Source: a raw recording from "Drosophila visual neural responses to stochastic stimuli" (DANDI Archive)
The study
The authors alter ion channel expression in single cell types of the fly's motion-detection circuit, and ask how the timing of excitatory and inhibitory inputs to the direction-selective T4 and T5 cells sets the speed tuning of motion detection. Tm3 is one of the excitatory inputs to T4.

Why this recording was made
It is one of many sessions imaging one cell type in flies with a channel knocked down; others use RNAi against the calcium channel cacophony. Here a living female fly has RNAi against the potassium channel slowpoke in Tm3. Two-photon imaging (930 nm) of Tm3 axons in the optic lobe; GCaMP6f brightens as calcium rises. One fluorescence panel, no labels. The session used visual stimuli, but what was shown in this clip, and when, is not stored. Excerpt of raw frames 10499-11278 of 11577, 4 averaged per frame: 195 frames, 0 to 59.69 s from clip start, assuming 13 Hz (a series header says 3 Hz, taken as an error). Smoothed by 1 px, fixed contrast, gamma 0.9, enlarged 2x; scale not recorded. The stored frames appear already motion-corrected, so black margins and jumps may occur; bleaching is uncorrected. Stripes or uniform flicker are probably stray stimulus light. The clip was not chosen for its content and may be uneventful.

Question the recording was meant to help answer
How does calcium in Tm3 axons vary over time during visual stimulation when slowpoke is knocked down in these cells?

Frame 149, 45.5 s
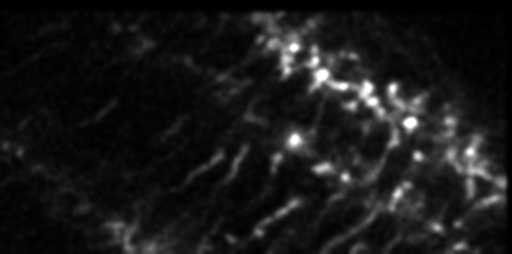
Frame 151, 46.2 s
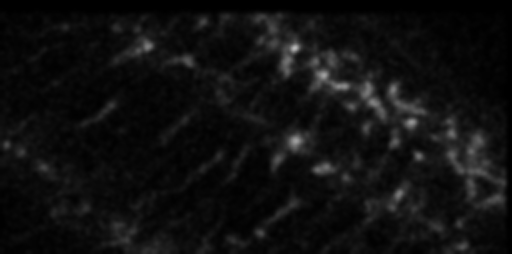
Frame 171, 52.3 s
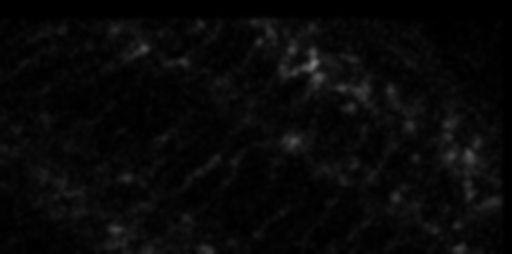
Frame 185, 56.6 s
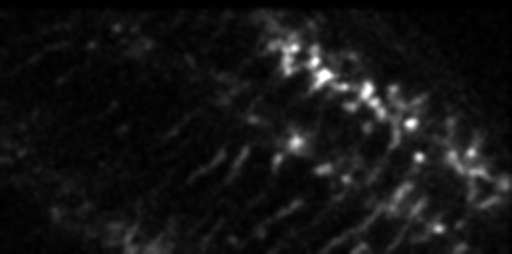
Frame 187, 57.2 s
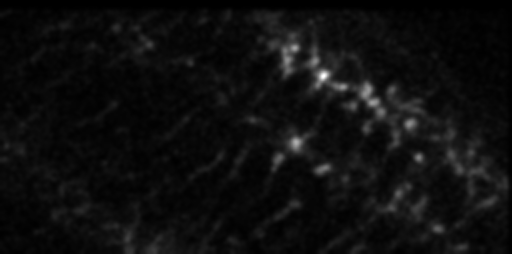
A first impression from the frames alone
Upper and central Tm3 columns tend to alternate in the dark. Seen: the centre peaks at 45.5 s while the upper arbor is dim; the upper group peaks near 48.0 s with the centre weak; the centre follows at 50.2 s, upper near 55 s, centre at 56.6 s and upper again at 59.7 s. During stimulation both groups rise together. Inference: this could be activity passing between columns, lateral suppression, or separate retinotopic drive. The plane also swings as the upper group brightens, so part could be focus.

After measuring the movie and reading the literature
Two Tm3 column blocks burst separately without stimulus
In one fly, after the stimulus light apparently went off, two neighbouring patches of visual neurons gave seven large calcium bursts, each confined mainly to one patch, but seven bursts are too few to show that the patches take turns.

The tests needed for 'alternation' did not support it. Dark correlation between the blocks is -0.05 (shift P = 0.51), the 1.85 s lag peak has P = 0.73, overlap P = 0.58 and event order P = 0.07 at best. Simulated antiphase trains pass the zero-lag test in only 16% of runs, so loose turn-taking remains undecided; a fixed 2 s lag would have been found in 98%. Tests that could not be run: a wild-type or dark control, the stimulus log, and axial motion.

What is seen is narrower. Tm3 neurons are ON-type columnar inputs to T4. In this one slowpoke-RNAi fly, stray light drops at 25.8 s and stays low (corner 7.5-12 to 2.1), probably because the display went dark. Several seconds later large bursts begin. Of those with dF/F of at least 1.0, 7 of 7 are confined mainly to one of two blocks of columns, two in the upper block and five in the centre, the other block reaching at most 16% of the peak. At a lower threshold it is 7 of 8. Whole columns rise through several layers, with a steady boundary and no visible front.

The blocks are coupled under stimulation and uncoupled afterwards. The headline 0.94 in light is inflated by on/off steps: it is 0.73 within responses and 0.57 within gaps. Frame-to-frame changes correlate 0.75 in light and 0.00 in the dark.

Measurements against my reading: the upper block rises about 0.5 in two central bursts; the central patch match at frame 157 (0.78) is just outside the quiet-frame range, so slight focus change is possible; and only 1 and 5 quiet frames matched the shifts of the two upper bursts. In-plane motion explains about 10% of variance. Averaging and clipping cannot by themselves make seconds-apart bursts, but the excerpt is short.

None of five other movies tests the dark period. Patch events in two of them, which I first read as stimulus-independent, are phase-locked to the 10.2 s cycle (0.98, 0.99, three events each). That removes them as support and makes local visual drive, from light we cannot see, a stronger rival.

Cause and mechanism are untested, including any role of slowpoke. The record does not mention the effect and the paper could not be opened. The nearest paper opened, on antiphase sleep-control neurons, shows the anticorrelation that is missing here. What is left as new is separate block-wise Tm3 bursts in probable darkness: one fly, seven bursts.

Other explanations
1. Separate retinotopic drive by unseen ambient or dim light (about 28%). For: Tm3 is an ON cell, blocks view different directions, and patch events in two other movies have stimulus timing. Against: no stripe rise at bursts, irregular intervals. Light that the detector filters out cannot be excluded.

2. Lateral suppression or loose turn-taking (about 8%). For: confined bursts, order test P = 0.07 at best. Against: upper block rises slightly, not falls, in two central bursts; overlap not below chance. The test is underpowered.

3. Upper-to-centre passage after about 2 s (about 5%). For: 48.0 then 50.2 and 55.1 then 56.9 s. Against: lag P = 0.73, with 98% simulated power for a fixed lag; no front; 39.4 and 45.5 s bursts lack a strong upper predecessor.

4. Focus or motion as sole cause (about 6%). For: shifts at 52-56 s; the central patch match at frame 157 (0.78) lies just below the 5-95% range of quiet frames (0.80-0.91). Against: upper match at bursts (0.74, 0.80) is within the quiet range (0.65-0.81); 5 quiet frames with the shift of frame 180 and 1 with that of frame 157 show no upper rise; in-plane motion explains 12% and 10% of variance. Axial motion unmeasured.

5. Slowpoke-loss hyperexcitability as the cause (about 20%, overlapping the best explanation). Untestable here without a wild type or a dark control.

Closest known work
Nearest paper opened: PMC13724273 (passages). Sleep-control neurons of the two fly hemispheres alternate in antiphase through mutual inhibition. Same: separate population calcium transients in two groups of one cell type in the adult fly. Differs: central brain, demonstrated zero-lag anticorrelation, about 2 s period. Left as new: block-wise Tm3 bursts within one medulla in probable darkness (one fly, seven bursts).

PMC8891015 (opened, passages): patch recordings of T4 inputs including Tm3; Mi9 active in darkness. No block-wise Tm3 bursts in those passages.

PMC12672718 (opened, passages): optic-lobe model including Tm3, with ringing from feedback loops. Model of stimulus responses only.

PMC3012687 (abstract only): intrinsic fly brain activity; electrical, not columns.

PMC10168698 (abstract only): brain-wide activity tied to walking; not Tm3 blocks.

PMC3812233 (abstract only): spontaneous waves in adult mouse retina without inhibition; propagating.

Memory lead, not checked: stimulus-independent activity in the pupal fly visual system (searches ran out).

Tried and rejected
Alternation: not shown by correlation, overlap or order tests, but the zero-lag test had only 16% simulated power. Fixed 2 s lag: disfavoured (98% power). Travelling front: not seen. My earlier reading that patch events in two other movies were not locked to the stimulus: withdrawn, they are locked. Background-step size as a dark detector in other movies: not selective (up to 8.8 against 11.2 in the main movie), so I rely on their continuing cycles.

Raw-data handling: averaging 4 frames (0.31 s) hides faster order but cannot by itself create seconds-apart bursts; the movie is a single plane as described, so out-of-plane activity is missed; clipping blunts some central peaks; the excerpt gives only about 34 s of dark and stops about 23 s before the session ends, which limits event counts; stored motion correction cannot remove axial motion.

